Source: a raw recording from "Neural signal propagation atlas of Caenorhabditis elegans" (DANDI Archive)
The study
The authors activate single head neurons of immobilized, awake C. elegans one at a time with a cell-sized two-photon spot, usually about every 30 s, while imaging calcium across the head, to measure how signals pass between neurons and compare this with anatomical wiring.

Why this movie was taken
It is an excerpt from one of many such recordings, made to sample many neuron pairs; it was not chosen for its content. Worm 51 is an L4 larva, wild-type background (AML462), with nuclear GCaMP6s (brighter when calcium is higher) and the light-activated actuator GUR-3/PRDX-2 throughout its neurons. Left: fluorescence; small spots are neuronal nuclei, much larger blobs probably not neurons. Right: change from the first 7 s, orange up, blue down, saturating at ±100%, each frame averaged with the one before. A ring marks the laser's aim from 3 s before a pulse, red during it. Pulses: AVAL, 7.6 to 8.1 s; an unidentified neuron, 38.4 to 38.9 s. Frames are maximum depth projections (about 25 planes), 2 per second, 0 to 58.99 s, so nuclei at different depths can overlap. Motion and bleaching are uncorrected: movement gives paired orange and blue edges, and a flash only during a pulse can be artefact. Scale not recorded; orientation may be rotated or mirrored.

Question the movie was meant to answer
Does calcium change in the targeted neuron or in other neurons after each pulse, and if so where, when and in which direction?

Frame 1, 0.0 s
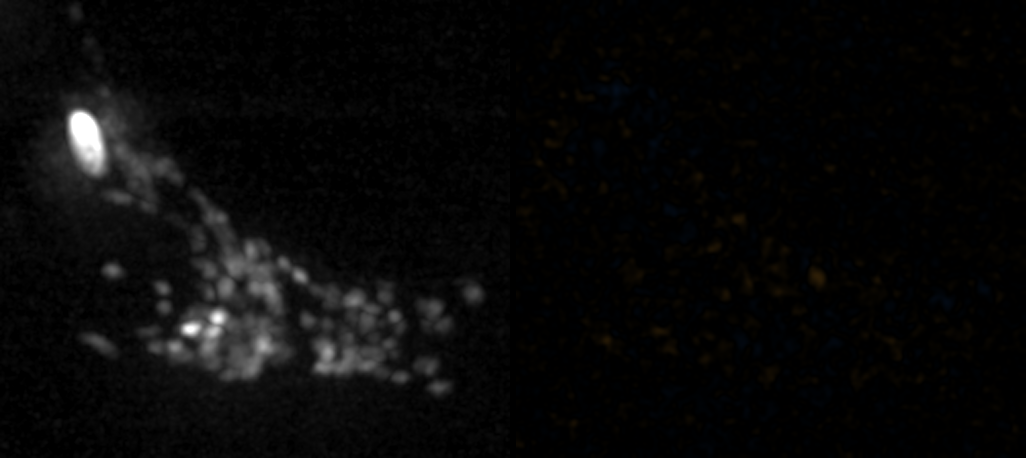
The system is the head nervous system of an immobilized, awake L4 worm, where nuclei pack into ganglia around the nerve ring, the neuropil in which most head neurons exchange signals through chemical synapses, gap junctions and neuropeptides. GCaMP6s sits in the nuclei, so the crowded small spots are cell bodies, while the connecting processes stay mostly unseen. Nuclear calcium generally follows depolarization with some delay and smoothing. The very large bright body apart from the ganglia is probably not a neuron.

GUR-3 with PRDX-2 makes the neurons light-excitable, so the two-photon spot should depolarize one cell at a time. The first target, AVAL, is the left member of the AVA pair. In other work, AVA drives backward movement through A-type motor neurons and is often co-active with partners such as AVE and RIM. The experiment asks whether AVAL responds and which neurons follow, upward or downward.

No pulse has arrived, and the network is near its baseline. Nuclei differ in brightness, which may reflect expression as much as calcium. Change is faint and scattered, with one nucleus at the edge of the dense ganglion group slightly above its early average, perhaps spontaneous activity or slight movement.

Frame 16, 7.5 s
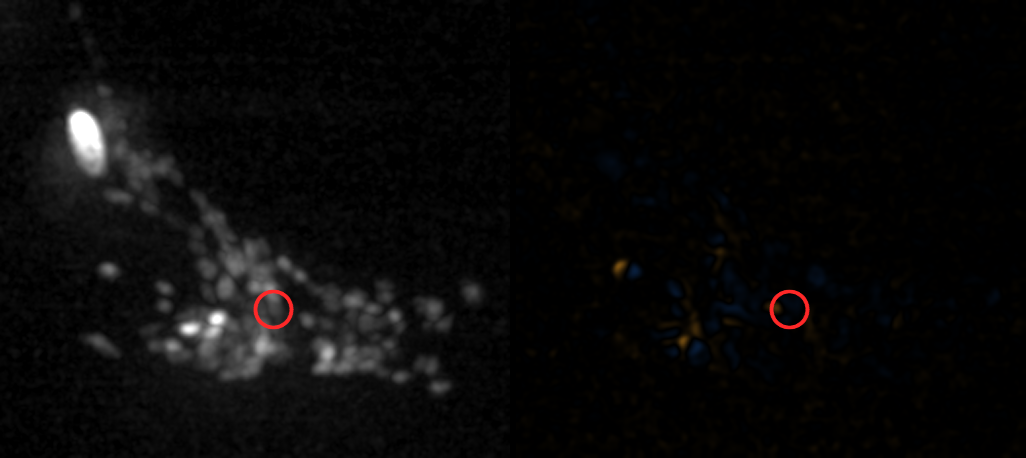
The head network stays mostly at rest until the laser reaches AVAL, with no neuron making a sustained calcium rise over the first 7 s. One neuron does the opposite. The nucleus noted earlier as slightly raised fades steadily in place, from about 30% above its early average to about 20% below it by 7.5 s, while most nuclei keep their brightness. It is probably coming down from earlier activity, and its decline owes nothing to the pulse.

At the onset of the pulse, AVAL itself shows no clear rise: its nucleus stays dim, with only a faint gain at its margin. That is not evidence of failure, because GUR-3/PRDX-2 must first depolarize the cell, and calcium must then build up and reach the nuclear GCaMP6s.

What else changes is tissue position. An isolated nucleus brightens on one flank and dims on the other, and the neighbouring ganglion shows similar paired edges, so the cells have shifted slightly. A brief muscle contraction, perhaps of the pharynx or body wall, could do this. The shift is already present at 7.0 s, before the pulse at 7.6 s, so AVAL stimulation did not start it.

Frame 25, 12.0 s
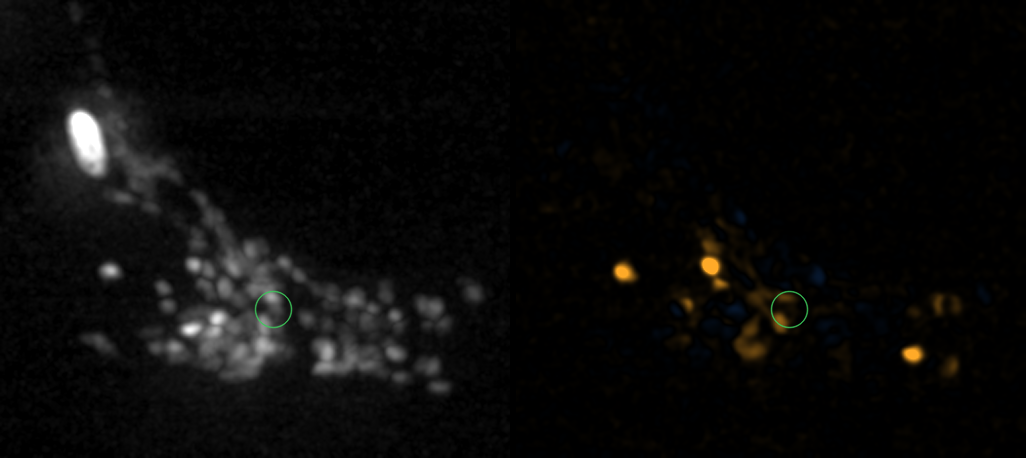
Several neurons in separate ganglia raise their calcium together, a delayed response that AVAL may have triggered. During the pulse only a diffuse haze surrounds the target, probably laser light, and by 9 s the tissue's position is almost back to baseline. A dim far-ganglion nucleus moves first, rising from 9 s and nearly doubling by 10 s. From about 10 s nuclei at the edge of the dense ganglion and elsewhere in the far ganglion follow. By 12 s a ganglion-edge nucleus and a second far-ganglion nucleus have roughly quadrupled, and the isolated nucleus is clearly raised. These three gain across their whole bodies with no matching loss beside them, so calcium explains them better than the slight shift still visible nearby.

AVAL is less convincing: signal rises modestly at the target's margin, possibly from overlapping neighbours, while its centre stays dim. Gains that begin 1 to 3 s after the pulse and take seconds to build suggest slow or multistep recruitment, perhaps helped by slow nuclear calcium, but a spontaneous change in network state is also possible. The responding cells are unidentified, so they cannot be assigned to AVA's usual partners.

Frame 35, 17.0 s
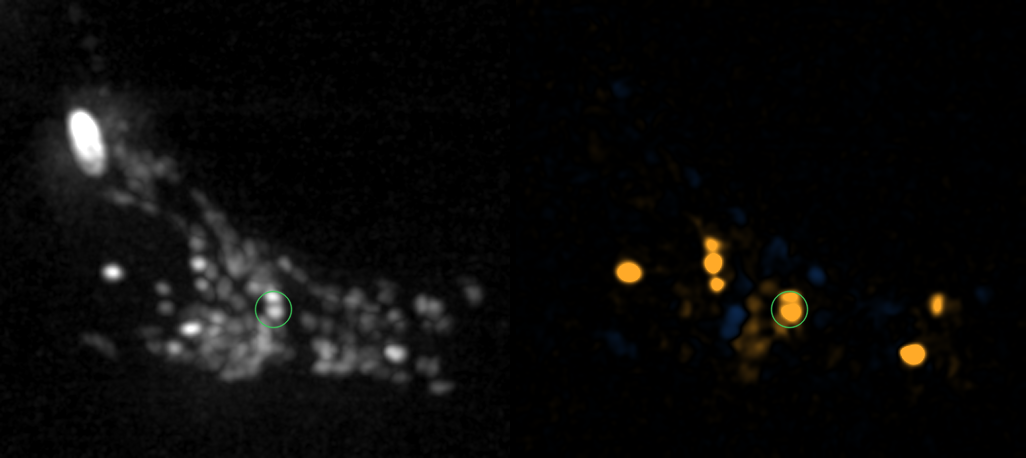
Calcium now climbs strongly at the AVAL target, but after the other responders. The weak gain at its margin at 12 s faded by 13 s, so it was not the start of this rise. Signal returns at 14 to 14.5 s and builds quickly, and by 17 s two touching nuclei within the aimed area are strongly raised. One is probably AVAL; the other could be a neighbour at another depth.

The earlier responders stay high, so this is a sustained state rather than a brief transient. The nuclei flanking the strong one at the ganglion edge join it, and a second nucleus in the far ganglion strengthens.

A rise beginning about 6 s after the pulse does not rule out direct drive: in other recordings of this dataset several targets also began to climb only about 3 to 6 s after their pulse. What fits poorly is spread from AVAL, because other neurons rose first. Network recruitment is the alternative, perhaps into the backward-command state where AVA and AVE are often co-active.

Two touching bright nuclei in the dense ganglion have meanwhile lost about a third of their signal. They and their equally bright neighbour hold their places, and the neighbour dims much less, so this is probably a real calcium fall beginning as the active group rises.

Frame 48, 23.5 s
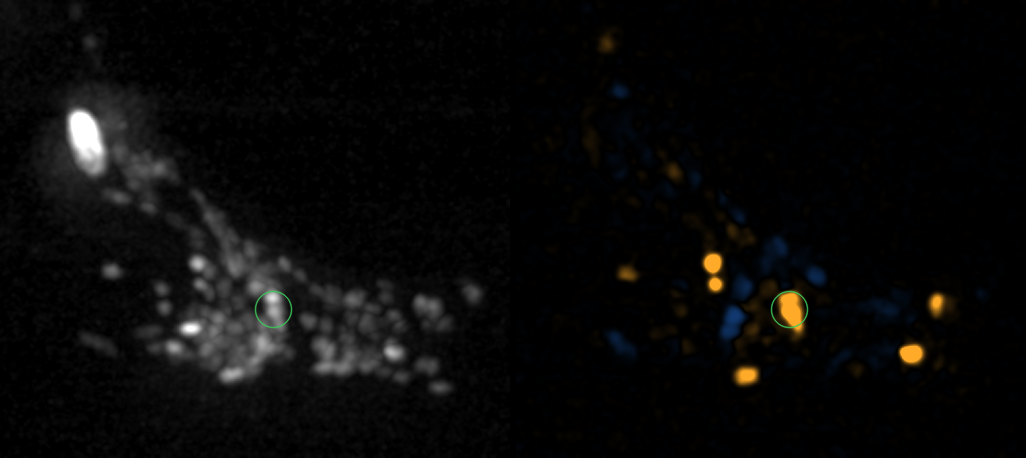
The co-active group is splitting, with some neurons leaving the high-calcium state while others hold it and one joins. The isolated nucleus falls steadily from about 18 s to a weak residual gain, and the upper neighbour in the ganglion-edge trio also fades. The other two members of the trio, the strongest far-ganglion responder and the nuclei at the AVAL target stay well raised, although the far-ganglion responder has already dropped from about nine times its baseline to six. If the target signal includes AVAL, it has stayed raised for several seconds with no new laser input, which suggests persistent network drive, perhaps a prolonged backward-command state. Immobilization changes which neurons are co-active with AVA (PMC8439659), so that state cannot be read from the partners alone. Slow clearance of nuclear calcium could add to the persistence.

A nucleus at the outer margin of the dense ganglion starts to rise at about 17 s and is strong by 23.5 s. It may be recruited late, or be inhibited until other activity falls; this movie cannot tell which.

The dimmed pair in the dense ganglion has lost about half its signal, and several other nuclei, in the far ganglion and nearby, are down by about 40%. Their bright neighbour is unchanged, as is the typical nucleus, so bleaching does not explain these losses. A group of neurons is probably losing calcium while the active group fires.

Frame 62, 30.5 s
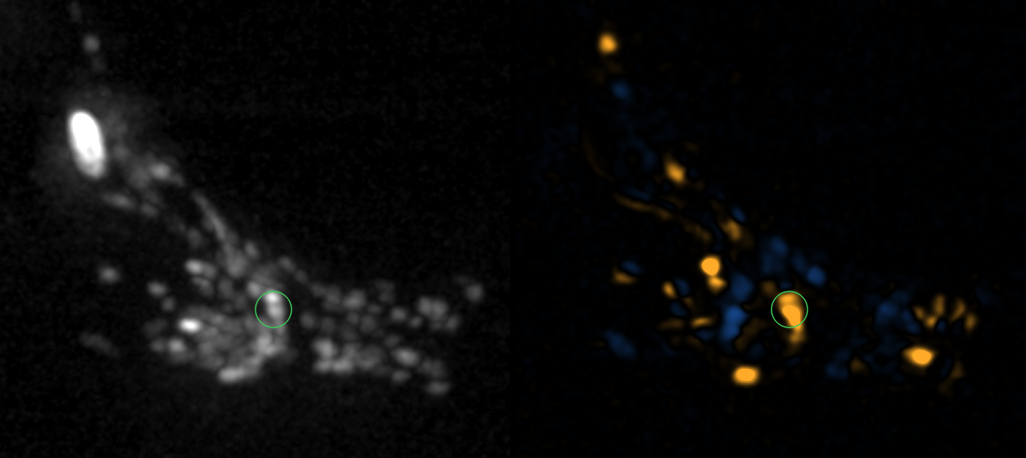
The high-calcium state outlasts the pulse by more than 20 s, but most of its first members are already subsiding. The strongest far-ganglion responder and the leading ganglion-edge neuron have lost about half of the gain they had near 17 s, though both remain several times above baseline. The outer-margin neuron, which joined later, is at its highest. At the AVAL target both nuclei stay raised, the lower one more strongly. Their frame-to-frame flicker is shared, so it comes from depth sampling rather than from separate bursts of activity. The second far-ganglion responder has also lost about half its gain.

An outlying neuron beyond the large bright body climbs gradually and is strong by 29.5 s, about four times its baseline, while one along the strand toward the main ganglia rises more weakly. Such late, slow gains could reflect indirect recruitment or independent activity.

From 29.5 s, nuclei at opposite ends of the cell group move slightly apart while the target stays put. This local stretch suggests muscle contraction or relaxation, and makes the new scattered gains and losses there unreliable as calcium signals.

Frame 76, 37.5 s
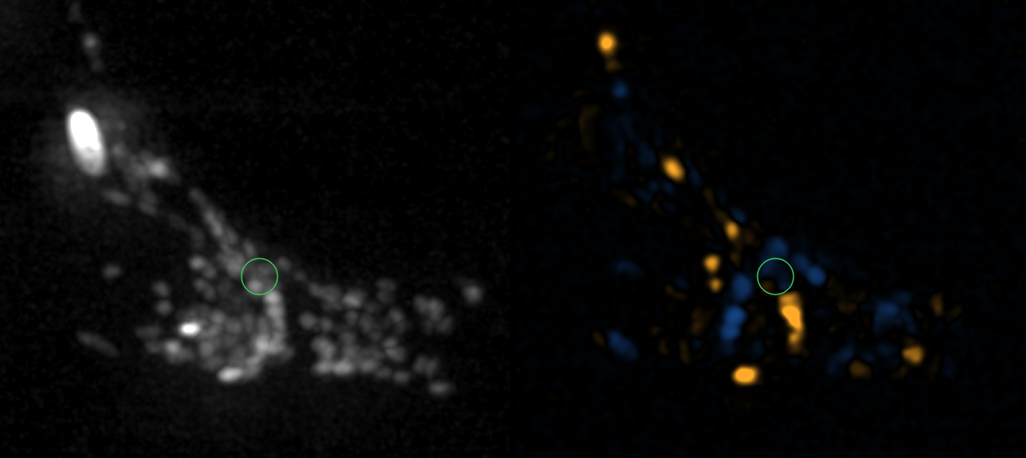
The high-calcium state that followed the AVAL pulse is winding down unevenly, nearly 30 s after that pulse. The strongest far-ganglion responder and the ganglion-edge pair have been declining since about 18 s, and both drop further after 33 s, to roughly a fifth to a third of their peak gain. The outer-margin neuron and the outlying neuron stay high, and the strand neuron near the large body is still climbing, now about double its early level. The nuclei at AVAL's position also remain raised, with the upper one weaker by 37.5 s. These different courses suggest each cell's own drive and calcium clearance, rather than a shared shutdown.

Nuclei in the dense ganglion and around the next target stay below their early level without moving, the lowest by 60% or more. The typical nucleus is almost unchanged, so bleaching cannot account for them; some are probably neurons quieted while the active group fires. One had been fading since before the pulse, so not every loss belongs to this state.

The scattered gains at both ends vanish by 31.5 s and briefly return at 33 s, which supports repeated small muscle movements rather than neural activity.

The next target, beside AVAL, is unpulsed and about 20% below its early level. Its stimulation will meet a network still recovering, so ongoing declines must not be mistaken for inhibition.

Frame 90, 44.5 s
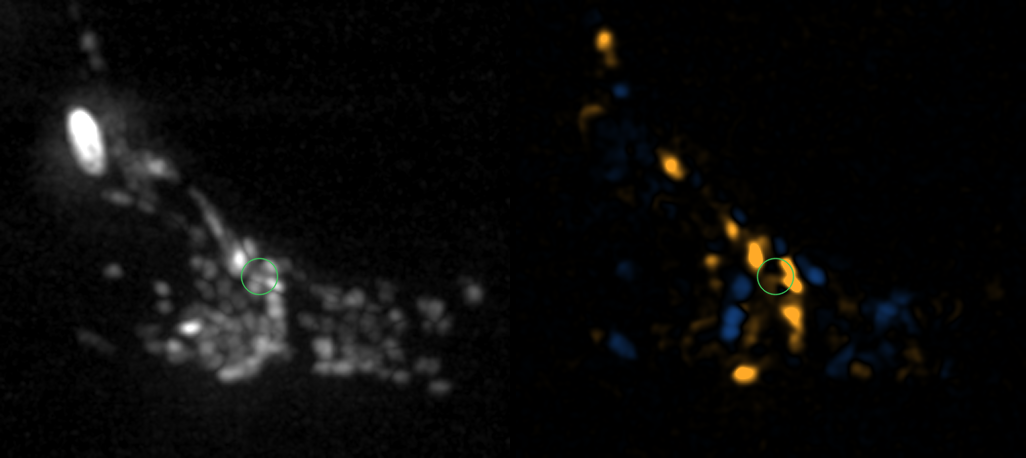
Several neurons at and around the second target raise their calcium after the pulse, a delayed local response. The haze inside the aimed area at 38.5 s is gone by 40 s, so it was probably laser light. A nucleus on the strand side of the target then begins to rise between 40.5 and 41 s and is strong by 42 s. Signal at the target's opposite margin starts near 42 s and is strong by 43.5 s. Both are about three times their early level at 44.5 s, while the lowered nucleus beside that margin holds its place, which argues against tissue shift.

The target's centre follows from about 43 s and is half again above its early level by 44.5 s, still climbing. The stimulated cell could be in the centre or at the margin, since several nuclei share the aimed area. Lags of about 2 to 4 s are close to those of other targets in this dataset, so slow GUR-3 signalling fits, though indirect recruitment or spontaneous activation remains possible.

The earlier active group is not clearly re-engaged: the ganglion-edge pair and far-ganglion responder end lower than before the pulse, continuing their decline rather than showing inhibition. At AVAL's position the lower nucleus stays raised without a lasting new step, while the upper one keeps weakening.

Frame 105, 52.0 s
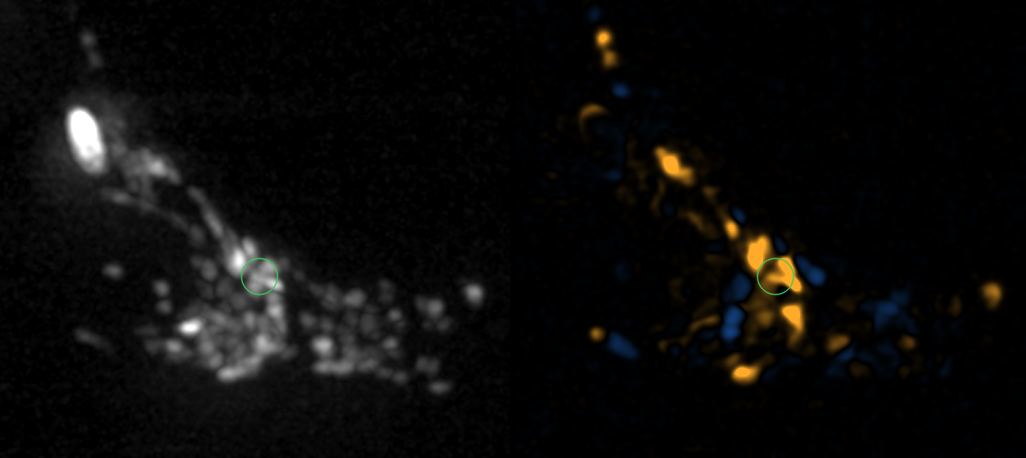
The response around the second target has become a sustained high-calcium state, still present 13 s after the pulse. A touching neighbour of the strand-side nucleus joins strongly by 47 s. The target's centre climbs steadily to more than double its early level near 50 s and is still there at 52 s, so nuclei inside the aimed area are clearly active and the targeted neuron is probably among them. The lowered nucleus beside it stays low and in place, so the pattern is not simple displacement. Continuing depolarization or slow nuclear calcium clearance could sustain it.

AVAL's position has now divided: its upper nucleus is nearly back to its early level, while the lower one stays about three times above, so the two belong to cells with different activity.

Farther away, an isolated nucleus at the outer end of the far ganglion climbs from about 49 s and has about doubled by 52 s, across its whole body with no matching loss. A lag of more than 10 s fits indirect or peptide signalling, but equally spontaneous activity. Another nucleus at the near end of the far ganglion rises and flickers in step with it. Shared flicker points partly to depth sampling, so their moment-to-moment changes cannot be trusted.

The strand neuron nearer the large body is still slowly rising, as it was before this pulse, and the outer-margin neuron holds. The outlying neuron has dropped to less than half its peak gain.

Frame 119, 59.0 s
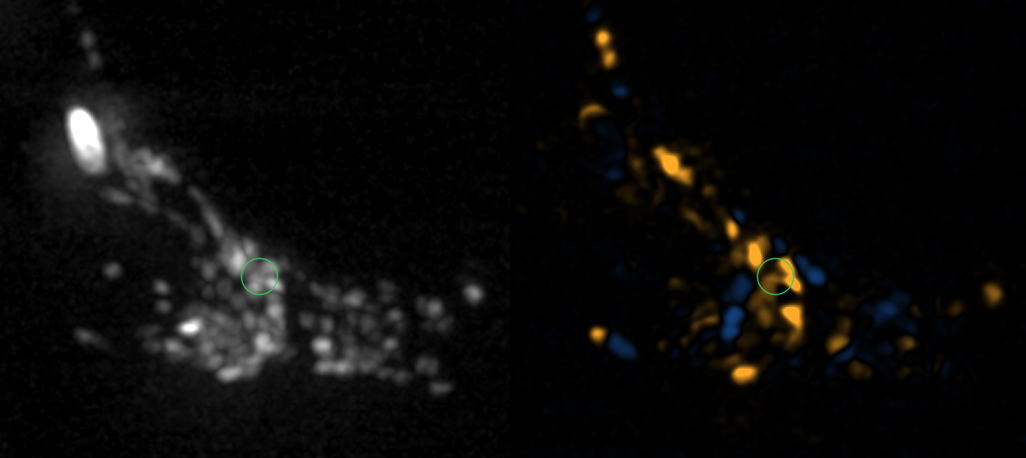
The response around the second target is winding down, about 20 s after its pulse. The strand-side nucleus loses about a third of its 52 s gain and its touching neighbour about half, leaving a narrower raised core. The target's centre loses nearly half of its gain too, while the far margin weakens more modestly. Because the lowered nuclei alongside hold their place, falling calcium explains this better than movement. Drive has probably eased while calcium slowly clears, although the local response has not reached baseline.

The isolated far-ganglion nucleus is brightest near 55 s, dips and partly recovers, still about double its early level at the end. Its partner at the near end of the far ganglion fluctuates in step, so the dips may be depth sampling and a true calcium fall is not shown. Its link to the pulse remains unproven. The outer-margin neuron and AVAL's lower nucleus stay high, the outlying neuron holds at a reduced level and the strand neuron near the large body is at its highest, so the decline is not network-wide and bleaching cannot explain it.

Both pulses were followed by delayed, long-lasting increases in some neurons. Without repeats, these sequences cannot separate evoked signals from spontaneous activity, and the persistent losses do not establish inhibition.

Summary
The worm's head neurons signal through synapses, gap junctions and neuropeptides; nuclear GCaMP6s reports their calcium with some delay. Before the AVAL pulse at 7.6 s no neuron rose in a sustained way, and one was already fading. Between 9 and 11.5 s about nine nuclei began to rise, including a far-ganglion neuron first, then ganglion-edge neurons, a stronger far-ganglion neuron and an isolated neuron. Nuclei at the AVAL target followed from 14 s and were strong by 17 s. The group then divided: the isolated neuron fell from 18 s, an outer-margin neuron joined from 17 s, and an outlying neuron was strong by 29.5 s. Ganglion-edge and far-ganglion signals declined from about 18 s, faster after 33 s. At AVAL's site the lower nucleus stayed raised to the end, while the upper returned to its early level by about 55 s. Other neurons, mainly in the dense ganglion, lost half or more of their signal from about 15 s.

After the second pulse at 38.4 s, a nucleus on the strand side of the target rose from about 41 s, signal at its opposite margin from 42 s and the target's centre from 43 s. The centre more than doubled by 50 s, then all weakened. Two far-ganglion nuclei rose after 49 s. A strand neuron climbed slowly from about 20 s to the end, regardless of the second pulse. Small movements accompanied these changes, one of them just before the first pulse.

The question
Partly answered. Calcium rose after both pulses, but a causal link is not shown. After the AVAL pulse, other neurons rose first (9 to 12 s) and AVAL's site later (14 to 17 s), so simple spread from AVAL fits poorly. The delay at AVAL itself is not unusual: in other recordings of this dataset several targets began to rise only about 3 to 6 s after their pulse. After the second pulse, nuclei beside the target rose within about 2 to 4 s, and the centre within about 5 s, more than doubling by 50 s; the targeted neuron probably responded, though overlapping nuclei prevent certainty. Some nuclei fell (15 to 37 s), mostly while the first active group was high. One began before any pulse, and the falls are not shown to be inhibition. One trial per target, overlapping depths and unnamed responders leave spontaneous activity possible.

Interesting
1. Neurons in separate ganglia rose before AVAL's site. Five other recordings showed at most a few such early rises, so a broad jump is not the routine result of a pulse. It could be a spontaneous shift in network state, or off-target or indirect drive. The order is fairly certain, the cause is not. Repeated pulses, sham pulses and worms lacking GUR-3/PRDX-2, with cells identified by NeuroPAL, would test it.

2. Co-active neurons stayed high for very different times: the isolated neuron for several seconds, the lower nucleus at AVAL's site and the outer-margin neuron to the end. Even the two touching nuclei at AVAL's site parted. Cell-specific drive or calcium clearance could explain this. I am fairly sure of the differences; drift and overlap could add to them. Tracking nuclei in 3D, and comparing with voltage or cytoplasmic calcium, would separate these.

3. Two touching bright nuclei in the dense ganglion lost half their signal between about 12 and 23 s and stayed low, while their bright neighbour and the typical nucleus were unchanged. Bleaching does not explain this, so these neurons were probably quieted as others became active. My confidence in the fall is high, in the link moderate to low, since the timing rests on one event. A calcium-independent reference fluorophore, then silencing the active group, would test it.

